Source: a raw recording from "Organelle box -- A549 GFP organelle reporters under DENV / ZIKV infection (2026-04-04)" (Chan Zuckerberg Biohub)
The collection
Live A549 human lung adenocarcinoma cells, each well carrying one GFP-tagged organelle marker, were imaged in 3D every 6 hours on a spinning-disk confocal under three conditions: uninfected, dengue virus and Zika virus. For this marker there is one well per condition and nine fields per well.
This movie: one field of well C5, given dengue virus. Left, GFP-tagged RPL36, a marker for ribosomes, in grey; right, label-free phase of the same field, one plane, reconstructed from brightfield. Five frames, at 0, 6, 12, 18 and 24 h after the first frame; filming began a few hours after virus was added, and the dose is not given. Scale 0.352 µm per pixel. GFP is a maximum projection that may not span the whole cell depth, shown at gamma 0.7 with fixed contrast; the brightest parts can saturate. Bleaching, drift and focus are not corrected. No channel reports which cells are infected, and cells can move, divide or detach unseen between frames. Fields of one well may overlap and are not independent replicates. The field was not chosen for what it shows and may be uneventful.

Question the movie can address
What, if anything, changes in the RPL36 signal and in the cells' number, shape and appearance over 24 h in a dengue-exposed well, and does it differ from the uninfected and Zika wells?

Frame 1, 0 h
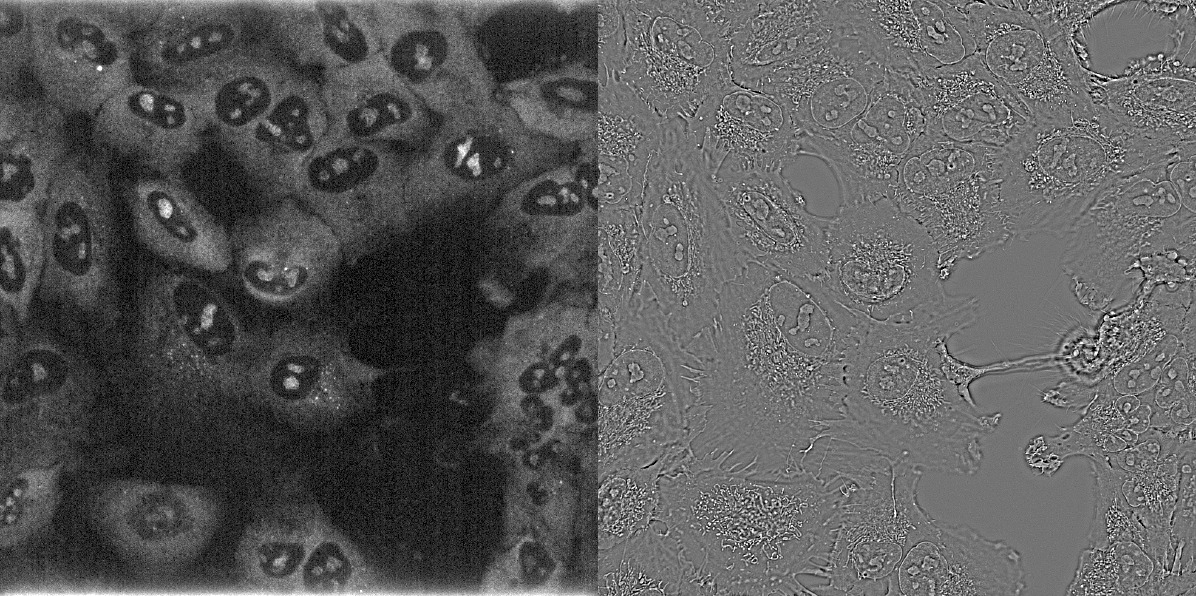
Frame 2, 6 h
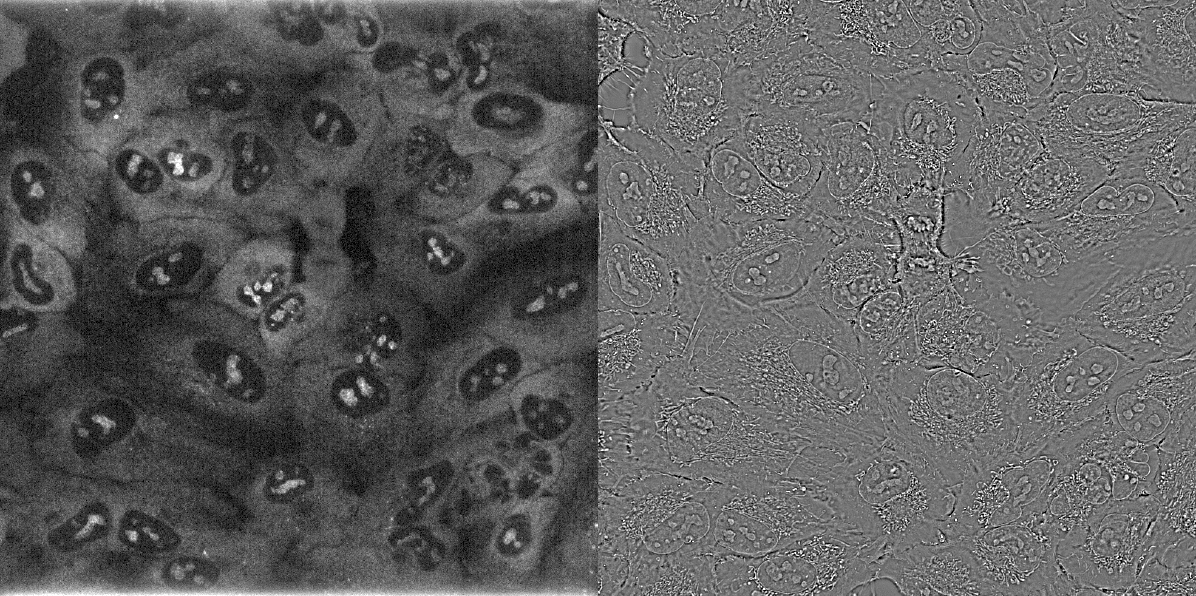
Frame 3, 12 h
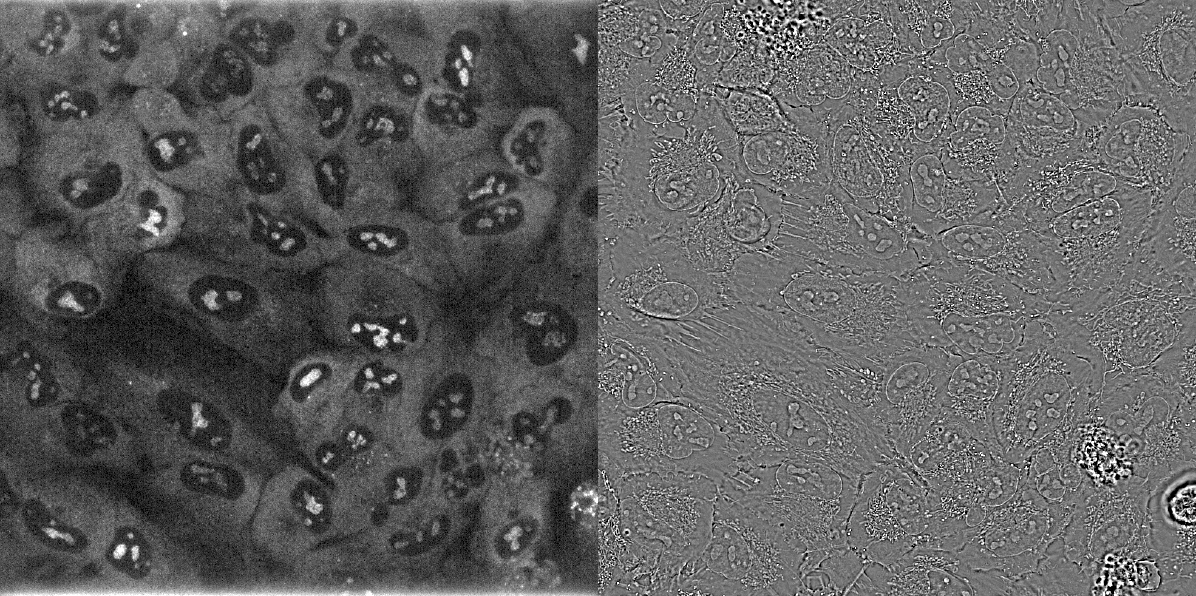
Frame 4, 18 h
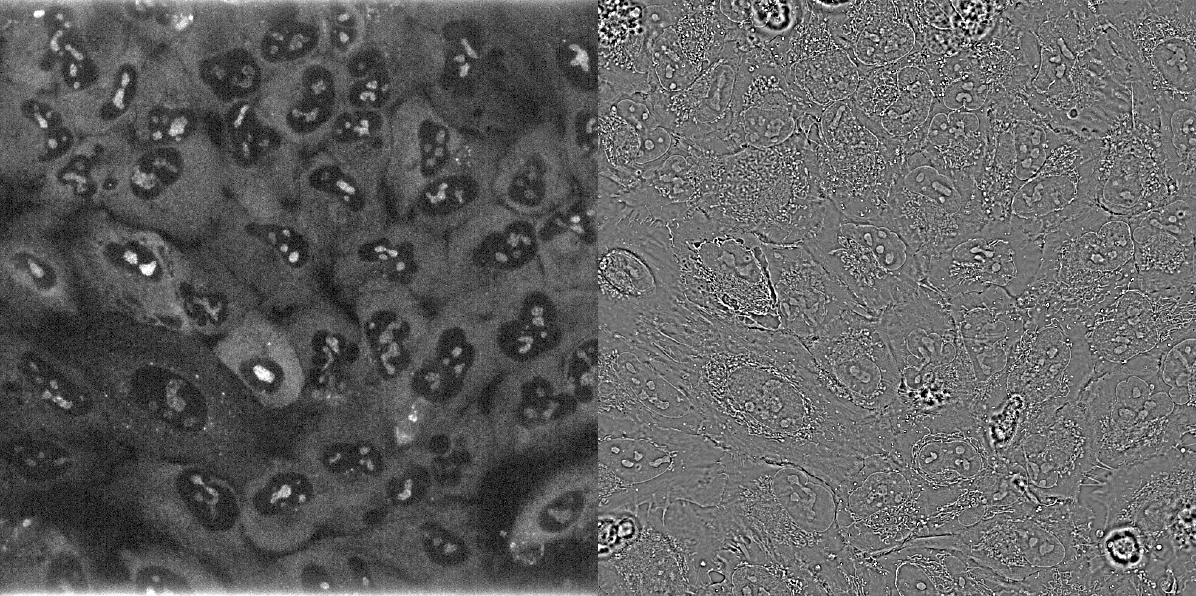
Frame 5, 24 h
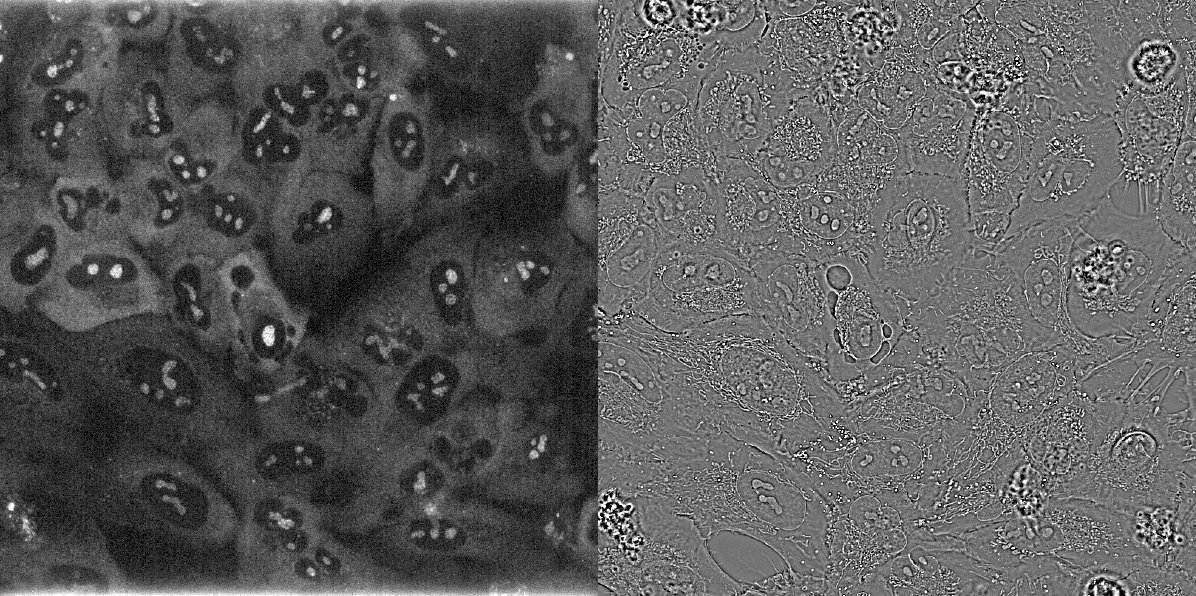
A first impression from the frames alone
Vacuolation or clefting may appear in turn in two nearby RPL36-high cells. Frames: at 12 h the upper bright cell has a round RPL36-poor compartment beside its nucleus. At 18 h a cell in about the same place has streaked cytoplasm and phase-visible clefts. At 24 h a bright flat cell without gaps lies there, while the second bright cell, smooth at 18 h, now has several round RPL36-poor compartments, the largest about 8 µm across. Inference: the same state may pass through both cells, about 6-12 h apart, and may reverse in the first. A local infection focus, a secreted stress signal, or a shared predisposition of high-RPL36 cells could each do this. Identities across 6 h gaps are probable, not certain.

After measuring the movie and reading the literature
Vacuole-ringed cells in virus-exposed fields at 24 h
At the last time point about seven cells in the four virus-exposed fields (three dengue, one Zika) held clear bubbles, against none seen in two uninfected fields, but the idea that the state passed in turn through two neighbouring cells and reversed in the first is not shown.

What could not be tested comes first. Passage of a state between two cells, with recovery in the first, needs continuous tracking, an infection marker and many vacuolated cells. Five frames 6 h apart give one pair, so that story is not supported.

Its last step is real. At 24 h the lower cell holds five or six smooth voids with thick phase outlines. The largest is about 7 µm wide, with RPL36 at a quarter of the surrounding level. At 18 h the upper cell has clefts along its edge. One cleft is RPL36-poor, but the region measured on the other was not. These may be border gaps.

The 12 h step is probably nuclear. That compartment has nucleoplasm-level GFP and a thinner outline than the voids, and it joins the nucleus. An uninfected cell has three similar bodies. Measured rims nearly overlap those of vacuoles, so shape and position carry part of this judgement.

The lower cell is likely one cell from 18 to 24 h. The upper cell is plausible over that interval but ambiguous from 12 to 18 h. Recovery is one possible case at most.

At 24 h, vacuolated cells appear in 4 of 4 exposed fields and 0 of 2 uninfected: one in the main field, two in DENV_0, at least one in DENV_5 and three in ZIKV_1. This suggests a sporadic late effect of infection. But there was one well per condition, about seven cells, and unblinded scoring, and both automatic counts failed. RPL36 exclusion was weak in DENV_5 and not validly measured in ZIKV_1.

Could processing have made the voids? A maximum projection fills dark spaces rather than creating them, and the outlines recur in an independent single phase plane, so the 24 h voids are not a display effect. Reconstruction may exaggerate rim thickness, and overlap in projection can make an outside gap look enclosed. The 6 h excerpting is a real hazard for identity and for any claim of order or recovery.

The nearest work I opened, a review, describes ER-derived vacuoles in Zika-infected cells; a Zika myoblast study agrees. What remains is at least four vacuolated cells in three dengue-exposed A549 fields. That virus caused them, and which organelle swelled, is untested. The ER and lysosome wells of the archive could address the second; stained, replicated wells are needed for the first.

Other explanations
1) Gaps at cell borders, or a shrinking cell body, rather than intracellular vacuoles: 25% for the 24 h cell, 50% for the 18 h clefts. For: voids ring the perinuclear body and clefts follow the edge; a Zika-field cell shows a shrunken body within a void. Against: the largest void looks enclosed by bright cytoplasm and has a closed outline in one phase plane. Overlapping neighbours could mimic enclosure in a projection.
2) Nuclear lobe or micronucleus: 80% for the 12 h compartment, about 5% for the 24 h voids. For the former: nucleoplasm-level GFP, thin outline, uninfected look-alikes. Against for the voids: thicker rims, elongated shapes, position at the edge; their GFP does not exclude it.
3) Cell engulfment: 10% here; likelier in one Zika-field cell beside a rounded body.
4) Well, culture or light stress unrelated to virus: 25%. Against: 0 of 2 uninfected fields, from one well only. Cell density was not counted.
5) High RPL36 predisposes: untested. Both cells are bright here; the DENV_5 and foamy Zika cells are not obviously so.
6) Secreted signal or infection focus: untested; one pair cannot separate it from chance.

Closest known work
Nearest opened: PMC6971992 (review, passages read). It says Zika causes extensive ER-derived cytoplasmic vacuoles and paraptosis-like death, by time-lapse and electron microscopy, citing Monel et al. 2017 (EMBO J), which I did not find or open. Same: large vacuoles in Zika-infected cells. Differs: the passages read do not report this for dengue, A549 or a ribosome marker.
PMC7508361 (opened, passages read): strong vacuolation in Zika-infected human myoblasts at 48 h, caspase-independent. Differs in cell and time; no dengue.
PMC9431523 (opened, passages read): Zika-induced damage in A549 by impedance and light microscopy; search words returned no vacuole passage.
PMC8121593 (opening of abstract only): dengue exposure vacuolates monocytic phagocytes within about a day. Differs: blood cells, no further viral replication.
PMC9267113 (opening of abstract only): a drug causes vacuolation in A549. Differs: no virus.
Left as possibly new: only the appearance in four clearly vacuolated cells of three dengue-exposed A549 fields with RPL36 exclusion, cause untested.

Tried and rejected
Two automatic detectors (phase ridges; radial rays) missed most vacuoles obvious by eye: they failed their positive control. At strict settings they gave 0 or 1 hit per frame, including 1 in an uninfected frame, so they do not support the field contrast. The loosest ray setting gave 7, 15, 8 and 4 hits at 24 h in DENV_1, DENV_0, DENV_5 and ZIKV_1 against 0 and 1 in uninfected, but hits were not checked, and DENV_1 already had 7-8 at 12-18 h when far fewer vacuoles were visible; not relied on. Manual-seed measurement failed for the two very large Zika voids, the foamy Zika cell, DENV5 a and the main-movie 24 h nuclear lobes (seed misplaced, ratio 1.40). Whole-field registration was inconsistent. A check crashed. My earlier wording that exposed fields are denser is withdrawn: density was not counted, and median GFP at 24 h overlaps (50-65 exposed, 60 and 66 uninfected).

